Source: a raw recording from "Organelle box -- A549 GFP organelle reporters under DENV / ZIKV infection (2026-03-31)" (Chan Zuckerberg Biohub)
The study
Live A549 human lung adenocarcinoma cells, each well carrying one GFP-tagged organelle marker, were imaged in 3D every 6 hours on a spinning-disk confocal under Dengue virus, Zika virus or uninfected conditions. The collection lets organelle reporters and label-free cell appearance be compared across these conditions.

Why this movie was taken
It is one field of an uninfected control well (B5), one of 18 uninfected fields with this marker (wells A5 and B5), alongside 9 Dengue and 9 Zika fields. No virus was added here. Left panel: GFP-tagged CLTA, a marker for clathrin-coated vesicles, shown as a maximum projection that may not span the cells' whole depth; gamma 0.7, fixed contrast, brightest parts can saturate. Right panel: label-free phase of the same field, one plane, reconstructed from brightfield. Both panels are grey; there is no nuclear or infection channel. Only 4 frames, at 0, 6, 12 and 18 h after the first; 0.352 µm per pixel. Cells can move, divide or detach unseen between frames. No correction for bleaching, drift or focus was added. The field was not chosen for what it shows, and fields of one well may overlap.

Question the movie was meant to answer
Without virus, how do the CLTA signal, its distribution in the cells, and the cells' number, shape and position compare across the 18 h?

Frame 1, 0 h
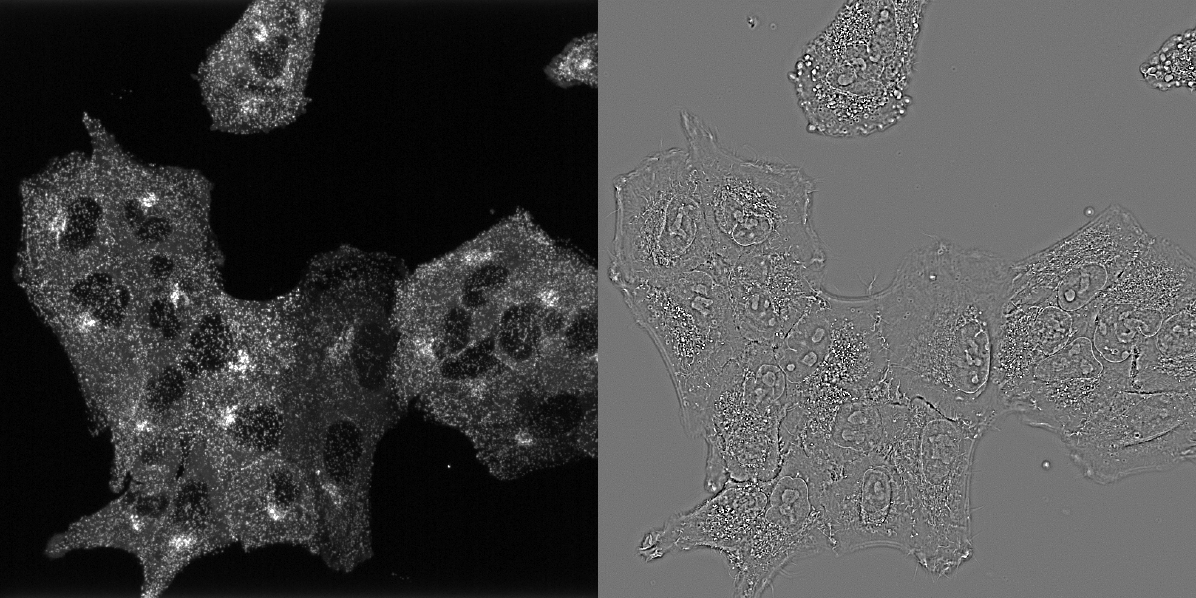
These A549 lung epithelial cells are running ordinary clathrin traffic with no virus added. CLTA is a clathrin light chain: with heavy chain it forms triskelia that assemble into coats and return to the cytosol when the coats are stripped. In other cells, coated pits at the plasma membrane last about a minute, and flat plaques on the adherent surface last several (PMC2731173), while coats at the trans-Golgi network and endosomes sort cargo. Dengue and Zika commonly enter by this route, so this well shows what the machinery and the cells do over 18 h without them. Six-hour sampling can reveal lasting redistribution, growth and movement, but not single coating events.

All three pools appear to be present. Fine CLTA puncta cover the cells out to their free edges, fitting coated pits and vesicles; those over the dark nuclei probably lie on membrane above or below, merged by projection. Most cells also hold a dense cluster beside the nucleus, compact in some and drawn out into streaks in others, probably trans-Golgi and recycling endosomes, and a diffuse haze that fits unassembled clathrin. Two cells, one above the other between the two groups, carry roughly a third to a half of their neighbours' CLTA signal yet keep the same layout, probably reflecting lower reporter expression.

The cells are spread and flat, joined in islands with open substrate around them, with distinct nucleoli and granular cytoplasm in phase. None is clearly rounded for mitosis. The isolated group above the island has a beaded margin, and a compact cell at the far upper corner is beaded too, perhaps from retraction.

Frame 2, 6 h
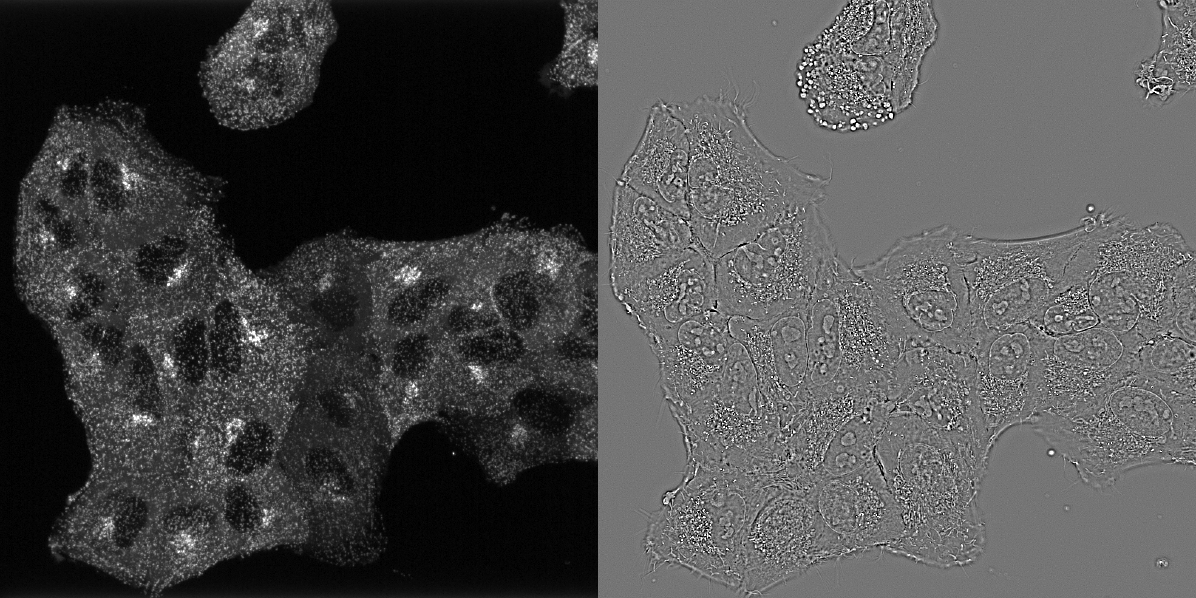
The islands are knitting into one broader sheet, probably through a mix of spreading, crawling and proliferation; the area the sheet covers has grown by about 13%. The narrow bridge of dim cells has widened, the upper notch has partly filled, and the crevice at the lower left has closed as broad lamellae replaced thin projections. The free edge where the bridge meets the right arm now runs smoothly, perhaps because neighbouring cells share actomyosin tension.

More nuclei are visible in the left-hand part of the sheet, including three rather than two at its top. Unseen divisions are likely, though rearrangement could contribute. The bridge now holds three dim cells rather than two; division of one of them could explain this, because daughters would inherit its low CLTA level.

CLTA keeps its layout, with puncta to the edges and clusters beside most nuclei, so clathrin organisation persists despite this movement. Its mean level per cell area is about 8% lower, which thinner, wider cells or bleaching could produce. The isolated group above, which phase now suggests may be two cells rather than one, keeps its footprint and bulges on one side, so it is not contracting; its margin carries larger refractile beads, possibly blebs or vacuoles. The compact beaded cell at the upper corner has lost most of its beads, and flatter cytoplasm now extends beside it.

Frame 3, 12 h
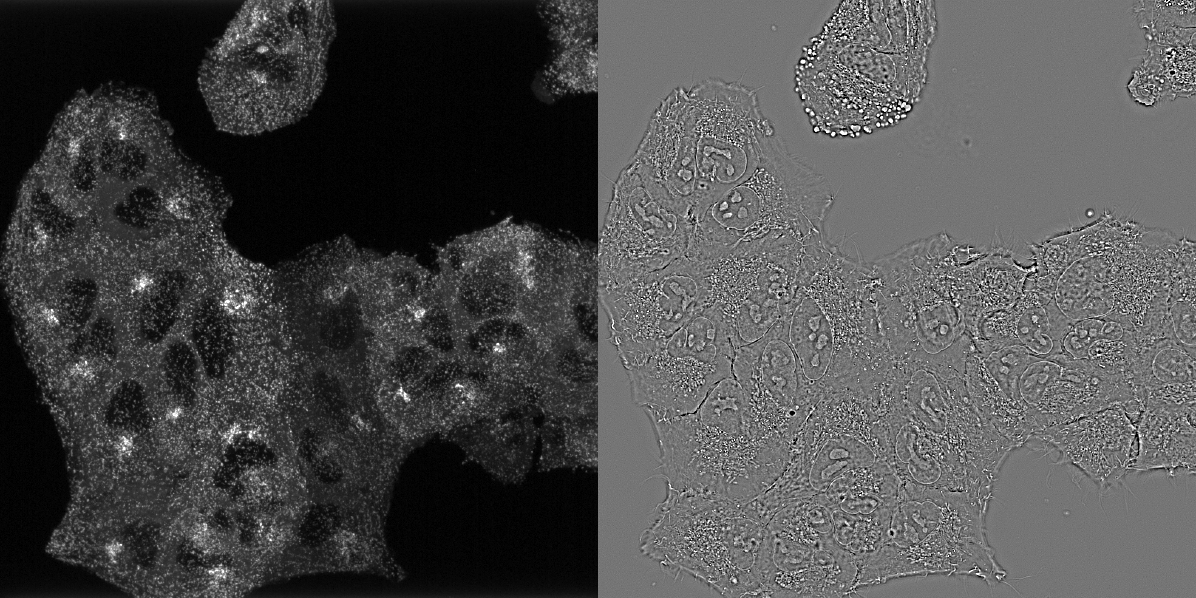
The sheet is still expanding, by about 9%, a little more slowly than before, and it rearranges within itself as it grows. Its upper end and left flank have advanced modestly, while the pointed lamella facing the open notch has shortened to a blunt edge. Neighbouring nuclei have shifted and turned, as expected when cells crawl while still attached. Smaller nuclei crowd together in the right arm and near the lower edge, probably after unseen divisions, although local packing could also contribute.

The free edge beside the bridge has become indented, so the smooth shared-tension border suggested at 6 h was at best temporary. Gaps also separate cells at the lower right, suggesting that some contacts are opening or being pulled.

CLTA still marks dispersed puncta and clusters beside most nuclei. The clusters move with their cells and some look looser, perhaps through reshaping of the Golgi and endosomes, while the mean signal per cell area slips by a further 5%. The bridge cells remain dim and now number four, one more than at 6 h, which supports stable low expression passed on through division. The isolated group stays attached, its beads fewer inside but persisting, and more numerous, at the margin, which argues against progressive detachment.

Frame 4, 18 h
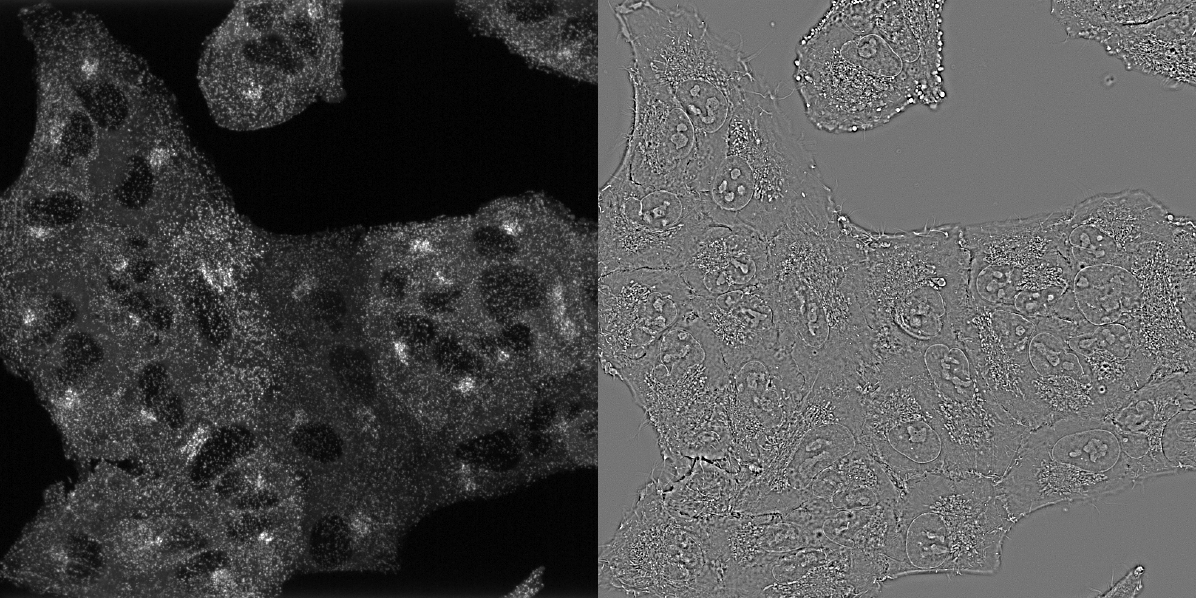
The sheet makes its largest advance, covering about a fifth more area than at 12 h, closing its concave borders again while other margins are pulled out. Dim cytoplasm has spread across much of the lower bay, and the lower-right gaps have sealed, so the contacts that seemed to be opening at 12 h were only temporarily separated. The border above the bridge is smooth once more, consistent with renewed actomyosin tension, though spreading alone could do this. Meanwhile, the upper end has stretched roughly 25 µm into a tapered extension, and a cleft has opened in the lower-left flank near the crevice that had closed by 6 h, probably as neighbours crawl apart. Flat cells have also moved well into the upper corner.

In the left part, two small, similar nuclei lie side by side, each with its own CLTA cluster, where one large elongated nucleus lay at 12 h: a probable pair of daughters that have already rebuilt their perinuclear clusters. The right arm stays crowded with small nuclei. No division was caught.

CLTA keeps its puncta and clusters beside most nuclei; one cluster next to the bridge has become streaky, perhaps as its Golgi and endosomes stretch with the cell, although similar streaky clusters were present at 0 h. The four bridge cells stay dim with sharp boundaries against brighter neighbours. Mean CLTA per cell area is now about 19% below 0 h, so its level has slipped while its layout has held. Over 18 h without virus, then, cell arrangement changes far more than clathrin organisation. The isolated group remains attached, with fewer marginal beads.

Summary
Clathrin light chain joins heavy chain to build coats that, in cells generally, form and come apart within minutes, at the plasma membrane for uptake and at the trans-Golgi network and endosomes for sorting. These uninfected A549 cells kept a stable clathrin layout while their sheet grew and kept changing shape. At 0 h, islands joined by a narrow bridge carried CLTA puncta out to their edges, with dense clusters beside most nuclei. By 6 h the bridge had widened and a lower-left crevice had closed, through some mix of spreading, crawling and probably proliferation. At 12 h the border beside the bridge was indented and gaps separated cells at the lower right. By 18 h both had closed, while the upper end had tapered and a cleft had opened in the left flank. Cells covered about 48% of the field at 0 h and 70% at 18 h. Small nuclei crowded the right arm and lower edge by 12 h, and a close pair replaced one large nucleus on the left by 18 h, so divisions probably occurred between frames. The clusters travelled with their cells and the puncta persisted, as expected if coat turnover holds a steady distribution while the cells move.

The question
The movie answers this partly. All four frames show the same CLTA distribution, with dispersed puncta, diffuse haze and juxtanuclear clusters; scored against local background, puncta per cell area fall only about 4%. Brightness does change: mean CLTA per cell area drops steadily, by about 19% over 18 h, and the brightest structures by about 28%. The mean also falls, by 12 to 16%, in the three other uninfected fields and in the one Dengue and one Zika field compared, so a decline of this kind is not a virus effect. Cell spreading, dilution by growth and bleaching could all contribute, and the movie cannot separate them. Visible nuclei increase, between 0 and 6 h on the left, by 12 h in the right arm and lower edge, and by 18 h on the left again, but entry across the field border prevents an exact count of divisions. Cell shape and position change most, with contacts opening at 12 h and sealing by 18 h. No cell is seen to die or detach, though losses between frames are possible. One field cannot represent all 18.

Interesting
1. The bridge cells stay dim, at roughly a third to a half of their neighbours' CLTA level, and number two at 0 h, three at 6 h and four at 12 and 18 h. A low-expressing lineage dividing in place would explain this. I am confident that the difference persists, and moderately so that it is inherited. Tracking every 10 minutes, plus staining for endogenous clathrin, would separate lineage, reporter expression and total clathrin.

2. The isolated group carries refractile beads that are most prominent at 6 and 12 h and fewer by 18 h, without obvious loss of CLTA puncta, and a compact cell at the upper corner loses its beads by 6 h as flatter cytoplasm appears there. They may be blebs, vacuoles or lipid droplets, and could mimic a virus effect, although no virus was added. Their presence and reversibility are clear but their identity is not. Membrane, lipid and fluid-phase dyes could identify them.

3. Some clusters are streaky at 18 h, beside the bridge and near the new cleft, but others were equally drawn out at 0 h, and their typical elongation does not rise clearly over time. The Golgi and endosomes may stretch and relax with their cells. I am only moderately sure, because projection could contribute. Golgi and endosome markers in 3D, with traction force or myosin inhibition, would test this.

